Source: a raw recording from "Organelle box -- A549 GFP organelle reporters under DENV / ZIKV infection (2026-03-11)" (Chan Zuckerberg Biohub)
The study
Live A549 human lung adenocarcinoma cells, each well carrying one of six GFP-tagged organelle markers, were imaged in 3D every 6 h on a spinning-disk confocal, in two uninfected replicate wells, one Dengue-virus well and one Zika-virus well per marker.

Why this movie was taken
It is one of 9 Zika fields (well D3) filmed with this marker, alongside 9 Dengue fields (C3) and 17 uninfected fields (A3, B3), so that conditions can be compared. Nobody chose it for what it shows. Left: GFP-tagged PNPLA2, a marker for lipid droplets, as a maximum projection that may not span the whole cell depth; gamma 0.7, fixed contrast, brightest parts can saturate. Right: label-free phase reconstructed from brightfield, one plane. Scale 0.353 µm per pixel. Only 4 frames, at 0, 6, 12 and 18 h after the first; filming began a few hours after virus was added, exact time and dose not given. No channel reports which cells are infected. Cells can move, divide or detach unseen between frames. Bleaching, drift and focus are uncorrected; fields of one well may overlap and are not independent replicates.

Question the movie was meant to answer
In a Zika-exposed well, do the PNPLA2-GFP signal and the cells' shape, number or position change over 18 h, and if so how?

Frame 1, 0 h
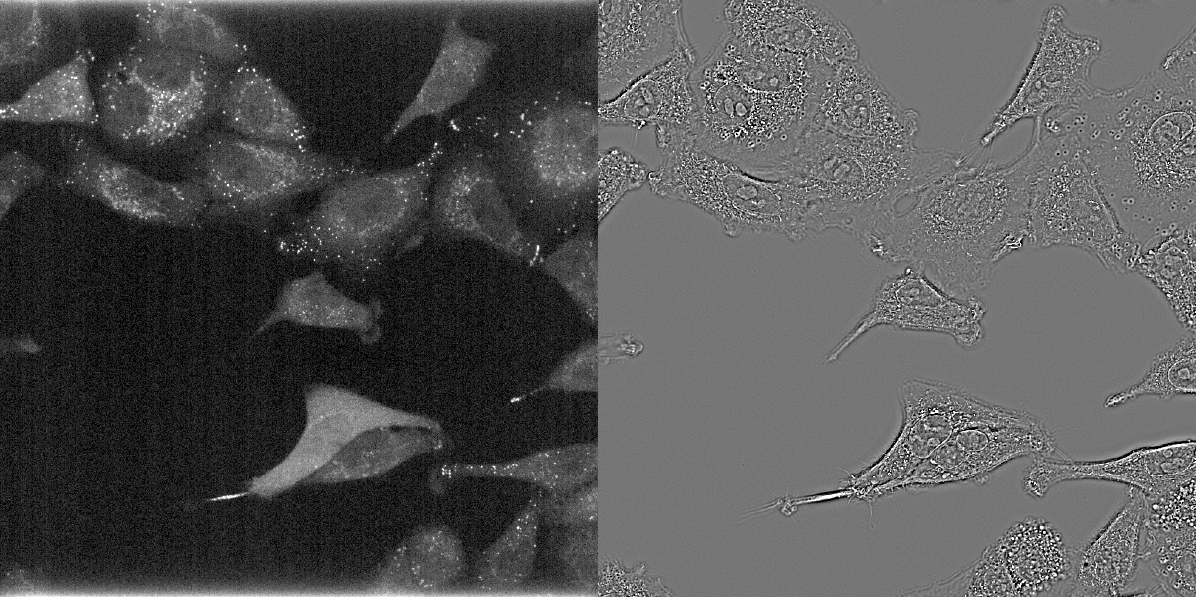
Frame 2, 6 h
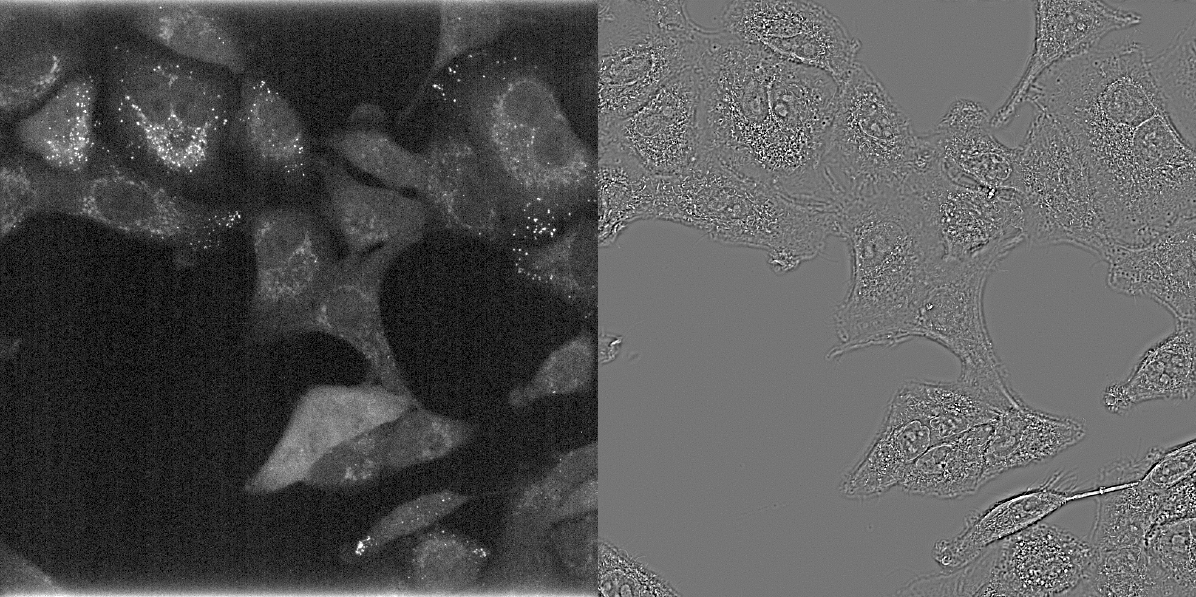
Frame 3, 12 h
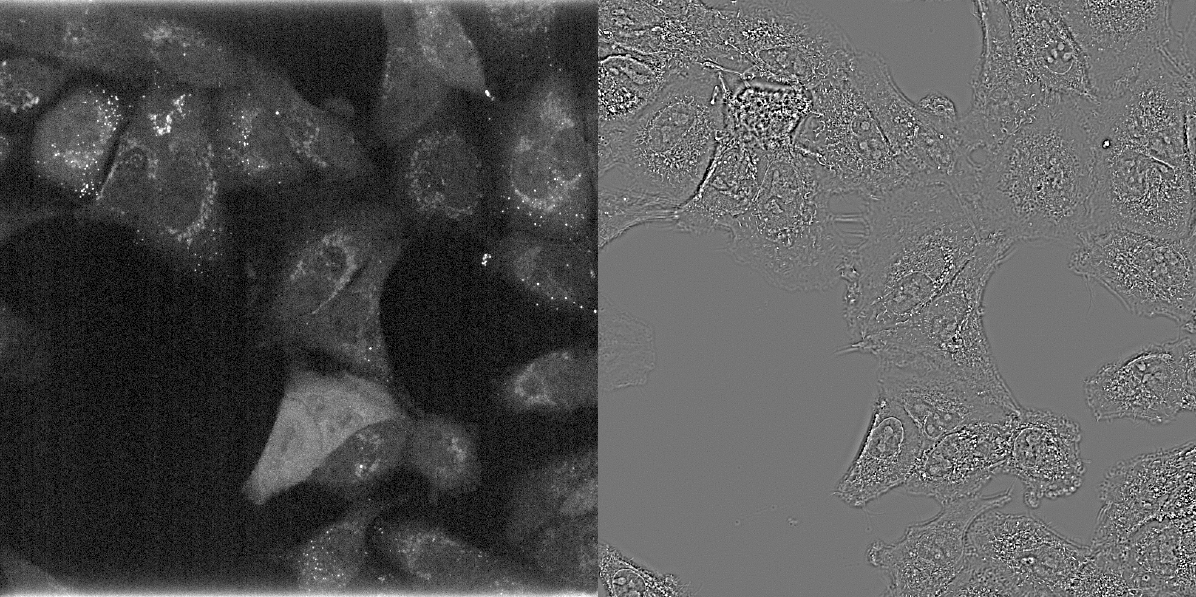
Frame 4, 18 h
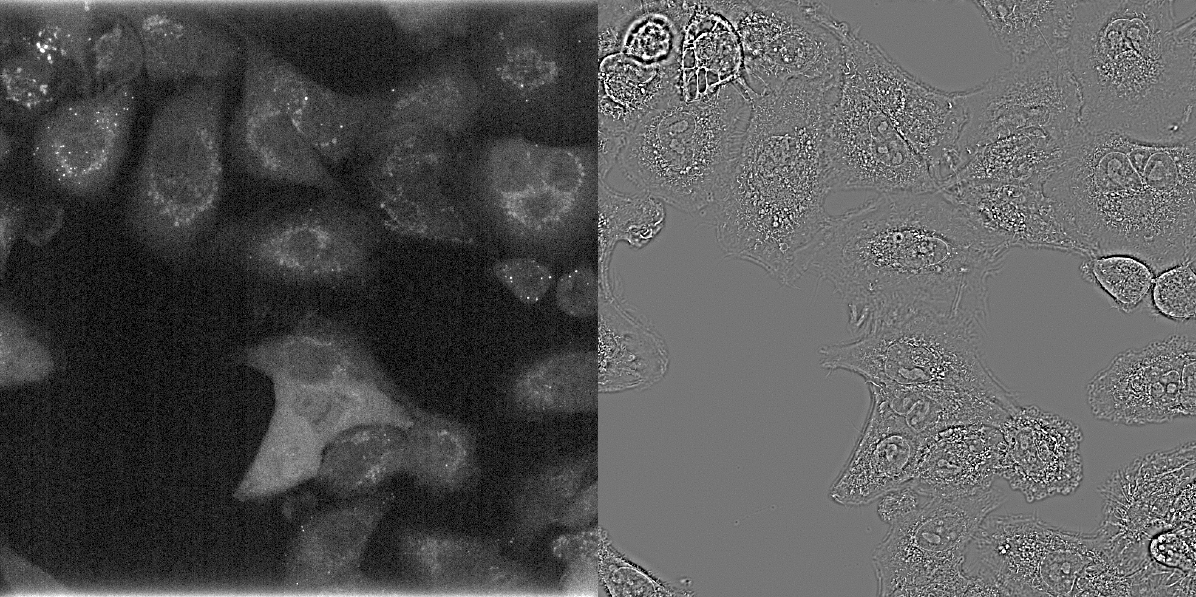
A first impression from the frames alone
Lipase shifts from bright droplet-like puncta to fine perinuclear arcs without a matching loss of cell signal. Seen: sharp PNPLA2 puncta at cell margins and around nuclei at 0 h give way by 12-18 h to finer, dimmer beaded arcs hugging nuclei. Earlier measurement: bright puncta per cell area fell by about half while typical cell signal fell about a tenth, and the three Zika fields examined lost more (about 40-50%) than three uninfected ones (17-25%). Known: PNPLA2 docks on droplets, which bud from ER, and flaviviruses replicate on ER and can alter droplet stores. Inference: droplets shrink or are consumed, or the lipase leaves them for ER or tiny perinuclear droplets. The Zika link is weak because the virus fields share one well, starting levels differ and softer focus could contribute.

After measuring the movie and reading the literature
Bright lipase dots fade; fine arcs merely persist
Over 18 hours bright dots of a fat-droplet lipase became much rarer in both Zika-exposed fields and the one Dengue-exposed field examined, but also thinned per cell area in one of three uninfected fields, so the fading is real while neither a viral cause nor a move of the lipase into arcs around nuclei is shown.

PNPLA2 (ATGL) is a lipase that sits on lipid droplets. The first reader saw bright lipase dots give way to fine arcs around nuclei, and suggested that droplets are consumed or that the lipase relocates.

Tests that went against this come first. The arcs gain no area (0.097 to 0.074) and are present at 0 h and in uninfected cells. Surviving dots are not finer. An objective count of dark round bodies in the phase image did not show bodies disappearing; instead fewer of them carried GFP, though most never did. Clearing of cell margins, striking in the main field (50 to 1), is reversed in the Dengue field (6 to 27). No lipid dye, infection label or z-stack is available.

What stands is a loss or dimming of bright dots. In the main field they fall from 383 to 113, and from 18.1 to 4.2 per 1000 µm² of cell, while median in-cell signal goes from 121 to 118. All four quarters fall, and matching sharpness across frames leaves 366 to 115. Background yields no such dots and comparable synthetic dots are recovered, but dots half as bright would mostly be missed, so fading and vanishing look alike. Focus cannot produce the main result; dots moving outside the projected depth cannot be excluded.

Is it the virus? After focus matching, totals fall 69% and 46% in two of two Zika fields and 56% in one Dengue field, but change by -19%, +21% and +35% in three uninfected fields. Totals flatter the controls, whose cell area grew more. Per cell area Zika_7 (-53%) matches uninfected1_1 (-54%). Exposed fields started higher, a coarse measure ends alike in all six fields, and each virus has one well. I put a viral contribution at 0.35; culture time with a fall from a high start is at least as likely.

The puncta are probably droplets: they coincide with phase granules in all 24 frames, although other granules would too. In one cell, by eye, marginal dots and underlying bodies are both gone by 18 h.

The record reports no result. Nearest is the finding that Zika lowers droplet number and volume in Huh-7 at 24 h; a second Huh7 study invokes lipophagy with unchanged ATGL protein, while neural cells show the opposite. What is left as new is a live reporter time course in A549, consistent with a known, cell-type-dependent effect and not proof of it.

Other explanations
1. Culture time, spreading and a fall from a high start, without virus: 0.4. For: uninfected1_1 falls 54% per area after focus matching, as much as Zika_7. Against: 2 of 3 uninfected fields barely change per area.
2. Well-to-well starting difference: not separable from 1 or from virus with one well per virus. For: exposed starts are higher.
3. Focus or truncated projection: 0.1 as main cause. For: half-width widens in both Zika fields, and matching cuts Zika_7's fall from 62% to 46%, so it inflated the earlier Zika contrast. Against: main field -69% and Dengue_0 -56% survive matching. Loss of puncta outside the projected depth is untestable.
4. Bleaching or reporter loss: 0.03. Against: in-cell median nearly constant in both Zika fields; Dengue_0 lost 17%.
5. Cell turnover and movement: contributor. For: cells enter, divide and pile up, and some rounded cells keep clumps. Against as sole cause: all 4 quarters fall in 3 of 3 exposed fields.
6. Lipase coat leaving intact bodies for cytosol or ER: 0.2. For: dark phase bodies persist while their GFP-positive share drops to 0 in both Zika fields. Against: most bodies never carried GFP, the share also varies in uninfected fields (0.06-0.36 in uninfected1_1), and arcs gain no area.

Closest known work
Nearest: PMC7381349 (opened at passages): ZIKV-infected Huh-7 at 24 h have fewer LDs and less LD volume, by LipidTOX with viral antigen. Same direction; differs in cell line, fixation, direct lipid stain and known infection. Left as new here: only a live PNPLA2-GFP time course in exposed A549, with infection unknown.
PMC9667116 (opened at passages): ZIKV lowers LD number, size and triglyceride in Huh7 via AMPK-ULK1 lipophagy; ATGL protein unchanged at 24 h. Compatible with fewer puncta and steady lipase signal.
PMC9992922 (opened at passages): opposite, LD accumulation and less ATGL at 48 h in ZIKV-infected neural cells.
PMC7316345 (opened at passages): ATGL drives LD lipolysis in HCV assembly; different virus and cells.
Not opened, abstract or opening only: PMC13162808 (LD biogenesis rises in trabecular meshwork cells); PMC10171163 (Aup1-driven lipophagy in flavivirus assembly); PMC3669214 (GFP-ATGL targets LDs).
The searches found no live PNPLA2-GFP study in Zika-exposed A549.

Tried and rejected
The 'margins first' reading was dropped: thin-cytoplasm puncta fall in 2 of 2 Zika fields but rise in Dengue_0 and in 3 of 3 uninfected fields. The claim that bodies are physically lost was narrowed to one cell seen by eye, because the objective phase count did not confirm it. A GFP-threshold mask covered 100% of one uninfected field and was replaced by a phase mask. The spike-in in a check was mis-scaled and redone. A check returned no output and was rerun as a check. Distance to the free edge was rejected because it changes as the sheet fills. Nucleus distance was not measured (no nuclear channel). Zika_1, Zika_8, Dengue_2 and uninfected2_2 were not opened (limit of 5).

